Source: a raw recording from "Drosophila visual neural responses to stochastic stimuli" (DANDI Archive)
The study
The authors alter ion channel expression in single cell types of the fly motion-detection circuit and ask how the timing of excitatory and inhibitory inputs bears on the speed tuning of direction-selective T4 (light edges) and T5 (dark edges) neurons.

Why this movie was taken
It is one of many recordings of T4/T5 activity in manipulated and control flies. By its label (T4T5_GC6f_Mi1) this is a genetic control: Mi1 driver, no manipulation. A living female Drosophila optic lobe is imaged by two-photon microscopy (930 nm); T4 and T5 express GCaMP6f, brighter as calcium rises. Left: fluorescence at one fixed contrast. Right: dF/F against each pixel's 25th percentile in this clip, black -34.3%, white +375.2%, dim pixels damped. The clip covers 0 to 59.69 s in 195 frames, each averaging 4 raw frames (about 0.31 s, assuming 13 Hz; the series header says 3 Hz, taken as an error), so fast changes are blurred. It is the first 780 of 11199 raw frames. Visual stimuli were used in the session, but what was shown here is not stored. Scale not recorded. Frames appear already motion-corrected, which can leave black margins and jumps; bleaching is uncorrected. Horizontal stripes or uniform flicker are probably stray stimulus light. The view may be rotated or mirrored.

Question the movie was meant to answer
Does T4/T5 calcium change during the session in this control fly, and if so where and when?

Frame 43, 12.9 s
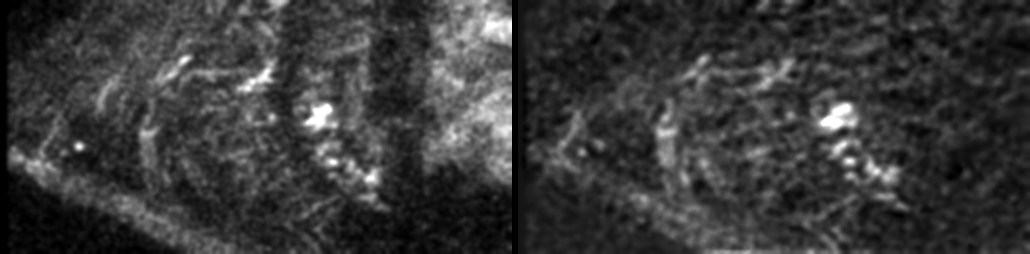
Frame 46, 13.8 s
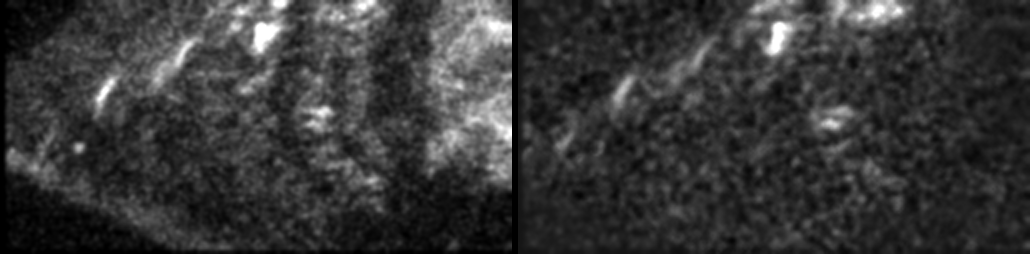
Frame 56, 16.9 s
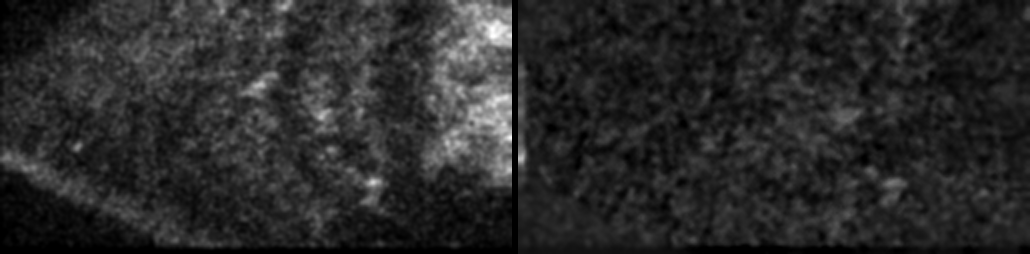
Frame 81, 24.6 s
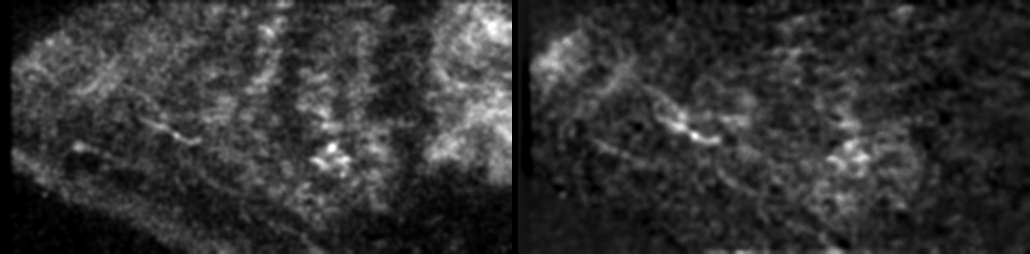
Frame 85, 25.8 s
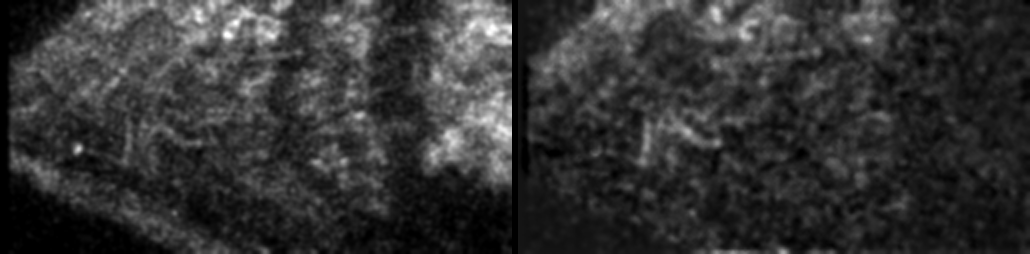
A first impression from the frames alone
One terminal site has different response kinetics for opposite sweeps, including a late, prolonged rise behind the reversed wave. Seen: in the first bout the site peaks sharply as the wave arrives (12.9 s), then keeps a tail of about 70% above rest at 16.3 s. In the third bout, with reversed travel, it strengthens at 35.1 s, after the leading activity has reached the neuropil edge (34.8 s). It stays raised to about 36.3 s, is still about 96% above rest at 37.2 s, and is faintly visible at 39.1 s. After the dark-edge bouts it falls within about two seconds. Known: GCaMP6f decay is normally much faster than these tails. Inference: the late rise could be rebound after null-direction inhibition, sustained drive from the bright screen, slow presynaptic calcium clearance, or a second cell with an offset receptive field.

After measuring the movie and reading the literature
Late calcium rise extends beyond one site
A bright spot of fly motion-detecting nerve endings really does light up late and fade slowly after one sweep of a probable light edge, but in that single pass many neighbouring spots also rose late, while few faded as much more slowly, and the cause is untested.

What could not be tested comes first. The claim of direction-dependent kinetics needs repeats; this clip has one pass per direction. Mechanism needs voltage imaging or blocked inhibition. Neither was possible, and the stimulus is not stored, so edge polarity is inferred from stray light.

T4 and T5 terminals form a map, so a moving edge lights them in sequence. The reader's site does what was described. In the first sweep it peaks at 12.9 s, halves in 1.2 s and is still about 90% above rest at 16.3 s. In the reversed sweep it peaks at 35.4 s, halves in 2.5 s and is 140% above rest at 37.2 s. The probable dark edges fade to a quarter in about two seconds. Realigning the frames leaves the site's figures nearly unchanged, though the upper lobe's contrast shrinks.

Two points change the reading. First, the site is probably two terminals: as the reversed wave passes at 33.8 s, the lower lobe rises to 2.81 and dips, the upper reaches only 0.64, and both then exceed 3 at 35.4 s. Second, late rise is not confined to it. Away from the site, 45 of 108 blocks at y 45-125, where the front had gone by, rose between about 34 and 35.2 s, against 0-4 in three null comparisons; only 7 of 80 did at the top of the frame.

Against calling it a general event: 63 of those 108 blocks did not rise by that criterion, peak order still follows the map (0.55), and every bout activates much of the tissue (47-75% of blocks). The slow decay is also not general. Of 207 blocks, 94 were slower in the third bout, 53 equal and 60 faster, with equal medians; 11 slowed as much as the site. Ring and field averages did lengthen, probably by mixing units. The reader's refutation test is therefore met for lateness in part, not for decay.

Cause is untested. Rebound is disfavoured because the lower lobe was excited, yet the upper lobe alone would fit it. Bright-screen drive may explain the first tail. Movement accompanies the activity peaks, but shifts on a dark screen gave little signal.

Could processing have made it? Averaging four frames blurs onsets to 0.31 s and cannot make a seconds-long decay. A single optical section may merge cells or change focus slightly. The 60 s excerpt leaves one pass each. The dF/F scale is not the cause, since I recomputed it.

In other movies, two-phase blocks occur in two of four usable ones; slow blocks are rarer than here. The source paper could not be opened. The nearest opened paper, PMC13211874, shows small T4 responses to light onset, not this event in the passages read. Verdict: a true measurement, a narrower reading, low interest.

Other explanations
1. Rebound after null-direction inhibition (about 10%). For: the upper lobe is nearly silent as the wave passes and rises about 1 s later. Against: the lower lobe is excited then, and many positions rise in the same half second. Needed test, inhibition block or voltage imaging: cannot be run here.
2. Sustained drive from the bright screen (about 15% as main cause; likely part of the first-bout tail). For: tail lasts to 22 s and ends once the screen darkens; tip regions stay at 0.5-0.7 in both bright periods. Against: the site is near rest by 41-43.5 s with the screen still bright; only 18 of 583 blocks stay above 0.3 in each bright period.
3. Slow presynaptic calcium clearance (about 5%). Against: decay at the same site varies with the bout (0.6 to 2.5 s).
4. Behavioural state or movement (about 20%). For: the tissue shifts near all four activity peaks. Against: the rise starts one or two frames before the measured shift at frame 115, though timing at 0.31 s a frame is coarse; shifts on a dark screen gave little signal. No behaviour is stored.
5. Focus artefact (about 7%). For: soma pattern correlation dips from about 0.93 to 0.91-0.92 and soma brightness rises about 10%. Against: realigned traces agree and the site rises 2.5-fold.
The numbers overlap and are not exclusive shares.

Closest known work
Nearest opened: PMC13211874 (passages read). T4/T5 terminal calcium to edges and full-field steps; control T4 have a small ON-step response (0.19 dF/F), larger when C2 or C3 is silenced and later with C3. Same: T4 terminals can respond to light onset as well as local motion. Differs: averaged data, manipulation; no late regional rise in controls in the passages read. Left as new: only one unrepeated late rise after the wave, with a few slowly fading terminals.
PMC6917495 (passages read): T5 voltage dips before the peak for null motion and hyperpolarises after it for preferred motion. Same: direction-dependent time course. Differs: voltage, T5.
PMC5582866 and PMC4978522, passages read: preferred enhancement and null suppression in terminal calcium; no seconds-long late rise in those passages.
PMC8371135 (passages read): contrast opponency in T5, sustained Tm9; background only.
PMC5047565 (passages read): terminal map for diagonal motion; no such kinetics in those passages.

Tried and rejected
My first reading, that late rise and slow decay were both field-wide, was narrowed: the rise is regional (45 of 108 blocks at y 45-125, 7 of 80 at the top) and the decay is not shared at block level (94 slower, 53 equal, 60 faster). Also set aside: stray light as the tail (0.90 remains at 16.3 s); in-plane displacement (realigned result agrees); one unit with two lobes (lobes differ at 33.8 s); generic slow indicator (median block half-decay 0.62 s in all four main-movie bouts). The two-phase count is permissive (49 blocks in main and 103 in rec_15982245 in the first bout).

